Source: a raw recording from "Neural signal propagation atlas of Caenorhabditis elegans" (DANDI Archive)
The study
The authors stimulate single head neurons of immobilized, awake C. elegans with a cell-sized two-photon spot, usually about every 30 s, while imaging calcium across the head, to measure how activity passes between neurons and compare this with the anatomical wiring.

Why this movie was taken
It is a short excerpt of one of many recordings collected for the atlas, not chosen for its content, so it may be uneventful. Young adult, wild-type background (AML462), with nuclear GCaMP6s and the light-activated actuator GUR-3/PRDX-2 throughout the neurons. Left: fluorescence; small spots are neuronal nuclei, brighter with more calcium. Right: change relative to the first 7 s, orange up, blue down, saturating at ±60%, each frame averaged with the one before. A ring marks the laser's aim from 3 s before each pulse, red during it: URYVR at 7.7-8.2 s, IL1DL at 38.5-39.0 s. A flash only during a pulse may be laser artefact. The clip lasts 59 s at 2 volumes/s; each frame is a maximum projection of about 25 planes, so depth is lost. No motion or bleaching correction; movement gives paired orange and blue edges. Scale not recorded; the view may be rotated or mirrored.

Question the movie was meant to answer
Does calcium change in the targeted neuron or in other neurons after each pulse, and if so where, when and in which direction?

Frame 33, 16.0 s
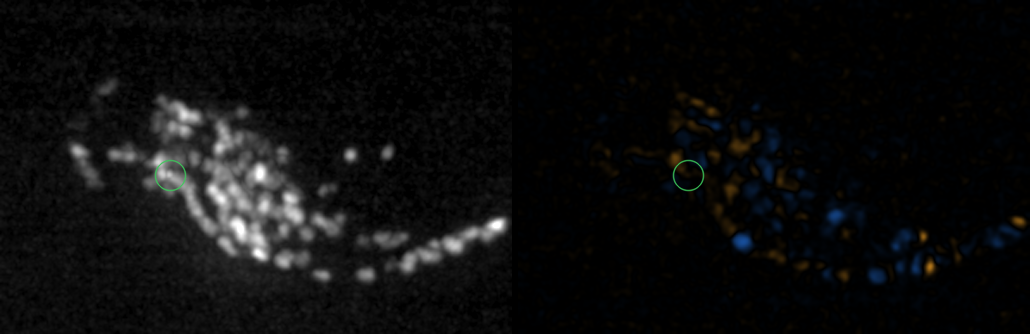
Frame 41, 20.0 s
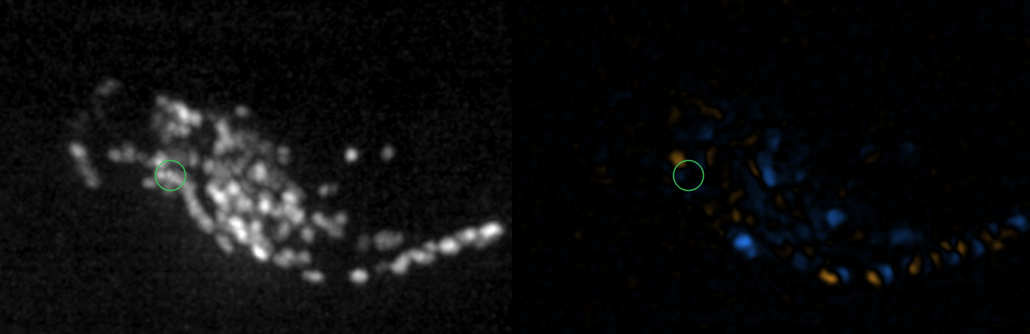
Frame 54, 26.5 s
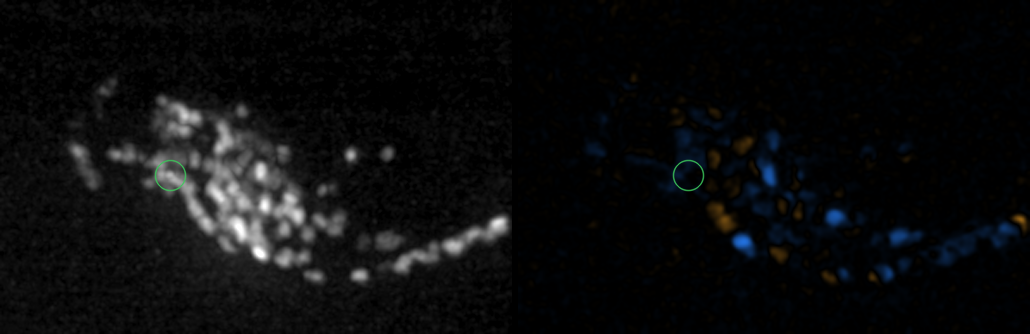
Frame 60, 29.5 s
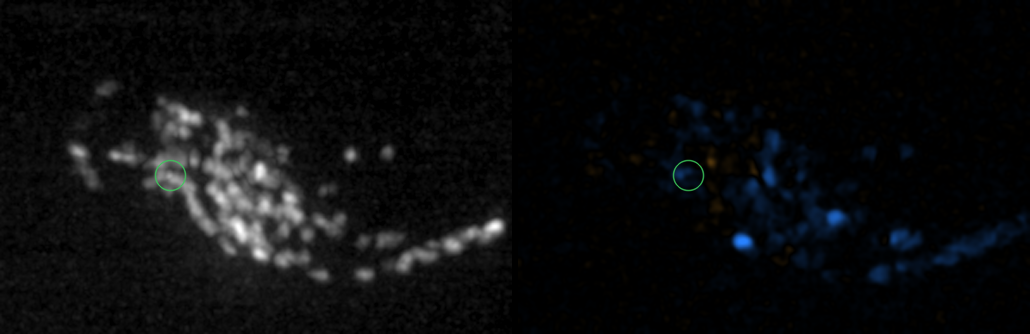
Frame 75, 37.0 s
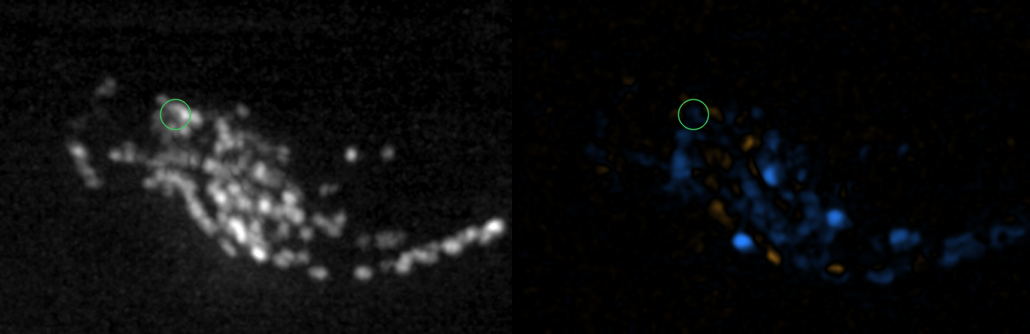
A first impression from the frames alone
A neighbour of URYVR rises slowly after each of two different targets is stimulated. Seen: the whole nucleus brightens from about 13 s, peaks near 45% at 17-19.5 s, sinks to about a third below its early level by 33-41 s, recovers from about 42 s to its early level near 50 s, and seems to be dimming again around 55.5 s. Both rises begin roughly 4-5 s after a pulse, and both high points come about 10-12 s after it. The first transient has no matching loss beside it. Inference: the cell may receive slow, convergent input from both targets (peptidergic or through several synapses), may sense scattered laser light through its own GUR-3/PRDX-2, or may have a spontaneous rhythm whose period happens to be close to the 31 s between pulses. The second rise is a recovery from a trough, so it is weaker evidence. The clip cannot separate these explanations.

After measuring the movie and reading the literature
Slow brightening beside a stimulated neuron, cause unproven
In one worm, a nerve-cell nucleus beside a laser-stimulated cell slowly brightened, dimmed and recovered within a minute, but two laser pulses are too few to tell a response from ongoing activity.

First, what could not be tested: this clip has two pulses, one per target, no sham pulse, no cell name for the nucleus and no depth planes. It cannot establish a response or a mechanism.

What is seen is one nucleus out of 55 segmented, beside the URYVR aim point. Without the pixels touched by the drawn ring, it reaches 1.48 times its early level at 16.5-19 s, falls to 0.60 at 33-41 s, returns to 0.97 at 49-52 s and ends at 0.84. Dividing by the head mean keeps the rise and recovery but makes the trough shallower, 0.71, and removes the late dimming. The spot stays in place within about a pixel.

The first reader's delay holds for the first rise, about 4 s after pulse start in every fit window, with a wide 95% range of 0.9-6.3 s. The second rise starts earlier, 1.5-3.25 s after its pulse, and is a recovery from a trough.

The projection could have contributed. Fast jitter is shared with a nucleus 17 px away (r=0.60; slow r=0.09), one drop at 20 s is abrupt, and neighbouring nuclei change in both directions. Overlap or depth movement in a maximum projection remains a 13% main explanation. The one-minute excerpt also makes two events look like a rhythm.

Is it pulse-locked? Shifting the trace gives p=0.03, in favour, but the nucleus was chosen by eye and imaginary pulse pairs starting from 3 to 13 s also score positive. By the same measure, 2 of 4 other movies with two usable pulses contain one such nucleus, one of them borderline. Rises begin in pulse-free windows in this movie and in 4 of 5 others, most in worm 104 (9-12 of 60). Against my reading, worm 14 has none, and in worm 81 rises follow the pulses (7 and 6 of 52) far more than pulse-free windows (0-1). Worm 104 may also be moving or changing state.

My inference is ongoing activity (about 55%), with a single slow response to URYVR next (18%). A shared follower of URYVR and IL1DL is about 7-8%.

The nearest paper opened is the source, PMC10632145: it reports variable downstream responses, little activation of close neighbours and extrasynaptic signalling, judged against unstimulated recordings. What remains new is one unnamed cell's trace over two pulses. Averaging this nucleus over the full recording by target, with 3D tracking and unstimulated controls, would decide.

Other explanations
1) Evoked by URYVR only, then decline and unrelated recovery: about 18%. For: first onset about 4 s after the pulse, stable across fit windows; aimed-at spot stays at 1.1-1.2 for several seconds. Against: one trial, 95% range 0.9-6.3 s.
2) Slow convergent input from URYVR and IL1DL (wired or peptidergic): about 8%. For: p=0.03 phase match; IL1DL area stays about 1.1 times its pre-pulse level. Against: two trials, second event is a recovery, best-fit delays differ, 2 of 4 other movies also yield one such nucleus.
3) Scattered laser acting on its own GUR-3/PRDX-2: about 6%. For: about 18 px from aim 1. Against: about 47 px from aim 2, delay of about 4 s is slow for direct activation (inference), and the paper says most close neighbours do not respond.
4) Depth movement, or overlap of nuclei in the maximum projection, as the main cause: about 13%. For: shared fast jitter, abrupt one-frame drop, neighbours changing both ways. Against: stationary spot, unshared slow course, no matching loss beside it at the peak.
5) Ring, bleaching or display scaling as the sole cause: excluded for the rise and recovery (ring masking, head division).

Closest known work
PMC10632145 (opened, passages), the nearest: same preparation and strain; reports that downstream responses vary in occurrence, amplitude, shape and sign, that most close neighbours do not respond, and unc-31-dependent signalling such as M3L to URYVL. What is left as new: only one unnamed nucleus's trace over two pulses, not a new kind of result.
PMC11228852 (opened, passages): the TWISP strain; soma-directed light should spare neighbours; no slow neighbour transient in the passages read.
PMC7615469 (not opened; abstract start only): dense peptide network; makes slow wireless input plausible in general, no data on this case.
PMC7014571 (not opened; abstract start only): nested slow dynamics in C. elegans; a lead only.
PMC7081613 (opened by search words): nothing on this point.

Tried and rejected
Ring overlap as cause: rejected by masking. In-plane drift: rejected. Loss from touching nuclei at the peak: not seen. Repeated frames: none. In my first draft I said the 4-5 s delay was unsupported for both rises and that sham rises occur in every movie; new tests show the first delay is about 4 s and worm 14 has no pulse-free rises. The first sham count included windows reaching into the second pulse, so a check replaces it. First script failed for a missing module.

